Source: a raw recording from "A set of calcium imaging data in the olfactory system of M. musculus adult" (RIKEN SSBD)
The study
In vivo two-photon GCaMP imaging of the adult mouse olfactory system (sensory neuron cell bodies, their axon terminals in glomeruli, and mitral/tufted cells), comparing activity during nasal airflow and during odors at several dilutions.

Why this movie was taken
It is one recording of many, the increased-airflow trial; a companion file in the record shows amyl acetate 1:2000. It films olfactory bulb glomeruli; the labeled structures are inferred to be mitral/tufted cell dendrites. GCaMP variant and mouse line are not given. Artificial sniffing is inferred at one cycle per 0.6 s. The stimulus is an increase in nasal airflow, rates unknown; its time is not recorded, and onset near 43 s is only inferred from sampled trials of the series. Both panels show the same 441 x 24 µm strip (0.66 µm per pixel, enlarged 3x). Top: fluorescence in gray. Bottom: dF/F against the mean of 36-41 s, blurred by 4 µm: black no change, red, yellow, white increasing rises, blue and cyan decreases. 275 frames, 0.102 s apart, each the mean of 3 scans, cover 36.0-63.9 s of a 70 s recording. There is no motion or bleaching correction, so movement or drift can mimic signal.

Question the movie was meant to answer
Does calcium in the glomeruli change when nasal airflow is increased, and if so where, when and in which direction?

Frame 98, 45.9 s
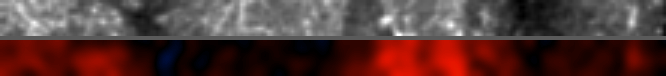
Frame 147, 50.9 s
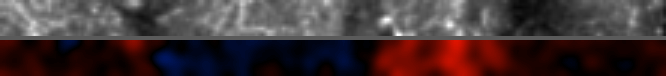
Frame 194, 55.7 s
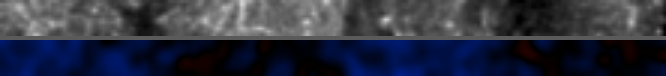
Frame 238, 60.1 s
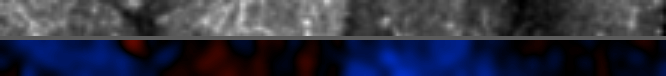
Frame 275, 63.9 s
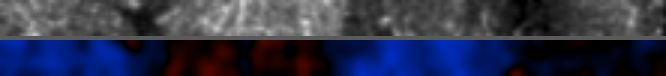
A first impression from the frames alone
Deep undershoot after the response, spatially broader than the response, with damped sniff swings. Seen: the territory beyond the gap crosses baseline between 55.4 and 55.5 s and keeps falling to a minimum near 56.6-57.8 s, so there is a fast fall followed by a slower one. The dip fills the narrow gap almost as deeply as the glomerulus (56.7, 59.1, 60.1 s), although the gap rose only briefly and weakly during airflow (43.1-43.9 s). In the kymograph the sniff bands are flattened and then slowly return, with a clear near-baseline peak near 60.5-60.6 s. Inference: the undershoot is not a scaled mirror image of the response. A tonic excitatory drive may have been withdrawn, inhibition may linger in juxtaglomerular tissue, or increased blood volume may absorb light. A small focus shift or low gap fluorescence could also exaggerate the gap value.

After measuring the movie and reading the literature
Bulb areas dim after strong airflow ends
In one recording, the brain areas that lit up when more air flowed through a mouse's nose dropped below their starting level when the response ended, and the brightest of them also pulsed more weakly with each artificial sniff; why is untested.

The cause of this undershoot cannot be settled from these files: there is one airflow trial, no flow record, no sensory-terminal imaging and no calcium-insensitive marker.

What is seen is clear. When nasal airflow increased, two stretches of the olfactory bulb strip brightened strongly and the territory between them hardly changed. After the response ended near 55 s, the brightened stretches sank below their starting level: main territory -27%, the narrow gap -25.5%, near end -11.5%, middle territory -2%. In main territory, edge, gap and near end, 12 of 12 later sniff cycles were dimmer than any of 11 earlier ones; in the middle territory, none were. Baseline was already falling, and measured from the last cycles before stimulation the main dip is -22.5% rather than about -26%.

Sniff-locked swings fell to 0.56 of their earlier size in the main territory and its edge, and to about 0.7 after allowing for lower brightness. The gap shows no damping beyond its dimming, and the near end little.

The first reader's broader footprint is not there: 32 of 32 dipping columns had also risen (50 of 51 at a looser threshold), and half-widths are equal in absolute fluorescence. The gap was not a weak responder; it rose by about 45%. The dip is still not a scaled mirror: 0.57 of the rise in the gap, 0.25 in the main territory.

The odor trial in the same field is the only comparison. Its main territory dips little and late, without significant damping. Its near end, however, dips and damps as in the airflow trial, so nothing at the near end is airflow-specific.

I favour a lasting reduction of ongoing excitatory drive to the main territory, at about 40%. Published work makes it plausible: basal glomerular activity depends partly on airflow, and suppressed mitral/tufted calcium usually accompanies reduced glutamate input. My test of it did not succeed. The early dip follows each column's rise better than its prior sniff drive, and the late dip does not distinguish them. That leaves lingering inhibition, and a real drop in delivered flow, open. Motion, bleaching and blood absorption fit poorly, though a local focus tilt in the gap is possible.

The source paper was not readable, so whether it plots this is unknown. A repeat airflow trial with recorded flow, imaged in both sensory terminals and mitral/tufted dendrites, would separate reduced input from inhibition.

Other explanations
1. Lingering inhibition (juxtaglomerular or other). For: the early dip scales with the preceding rise (r=-0.91); the gap dips 0.57 of its rise versus 0.25 next door. Against: little dip in the middle territory; the gap has its own slow odor response (still +27% at 51-55 s), so it may be another glomerulus edge. About 25%.

2. Delivered flow or sniff depth fell below its starting value. For: smaller swings at the same fitted frequency. Against: unequal across territories (0.56 main, 0.75 near). Flow unrecorded, so open. About 15%.

3. Slow baseline drift or state change. For: pre-stimulus decline in four territories; near end dips and damps in the odor trial too. Against for the main territory: a fast step at 55.4 s, then partial recovery. About 10% for the whole dip; it probably carries much of the near end.

4. Blood volume. For: seconds-long time course. Against: sharp border (-9% to -25% between columns 112 and 116); brightness-corrected swings still fall. About 4%.

5. Motion, focus, bleaching. Shift is 0.10-0.13 px (a 1 px control gave 0.8); 0.15 px would change the gap by 0.2%. Middle territory stable. But the gap's template correlation fell to 0.76 and it dips unevenly (-32% lower, -16% upper), so a local focus tilt there is not excluded. About 4%.

6. Low brightness or detector offset exaggerating the gap. The gap's absolute dip is about half the main territory's; the undershoot/rise ratio does not depend on offset.

7. Light from neighbours: a mixture fitted before 55 s predicts -0.015, measured -0.046. Not sufficient.

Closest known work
Nearest opened: PMC8059884 (passages). Same: mitral/tufted calcium suppression mostly accompanied by glutamate input below baseline, possibly from sensory neuron adaptation. Differs: odor-evoked. Left as new here: an undershoot after an airflow response, seen in one trial.

PMC13116878 (passages opened). Same: basal glomerular activity is partly airflow-driven, differs between glomeruli and falls when a nostril is plugged. Differs: awake, minutes; no after-stimulus dip in the passages.

PMC6597857 (passages opened): inhalation-linked suppression visible with GCaMP, dependent on baseline, also with clean air; 0.25 Hz, no airflow step.

PMC3578271 (passages opened): OFF and inhibited responses in juxtaglomerular cells and glomerular regions; odor.

PMC12506969 (passages opened): airflow engages the inhibitory network; no undershoot passage returned.

PMC5719977 (passages opened): mitral adaptation to background odor. PMC4585128 (opened, a check, no undershoot match): abstract attributes habituation to reduced peripheral input. PMC3027679, PMC3398873: abstracts only. PMC6596515 (Wu 2017, airflow): not in the open collection.

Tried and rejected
Rejected: a broader footprint (32 of 32 dipping columns had risen). Withdrawn after a block bootstrap: that the late dip tracks prior sniff drive better than the rise; the difference CI spans zero, and early the rise is the better predictor. Withdrawn: airflow-specific damping in the near end (also in the odor trial) and real damping in the gap. The early-dip column regression (R2 0.89) has correlated predictors and is not read causally.

Processing: each frame averages 3 scans and the gray panel is smoothed and gamma-coded; this cannot make a 12-of-12-cycle dip confined to some territories. The 4 um blur cannot widen a dip by 48 um, but dividing by dim baselines does make it look wider, and the offset kept in the dF/F panel shrinks the gap's rise. The excerpt ends at 63.9 s, so recovery is not seen; a 5 s baseline leaves drift in. Motion, added offsets and global bleaching were tested.

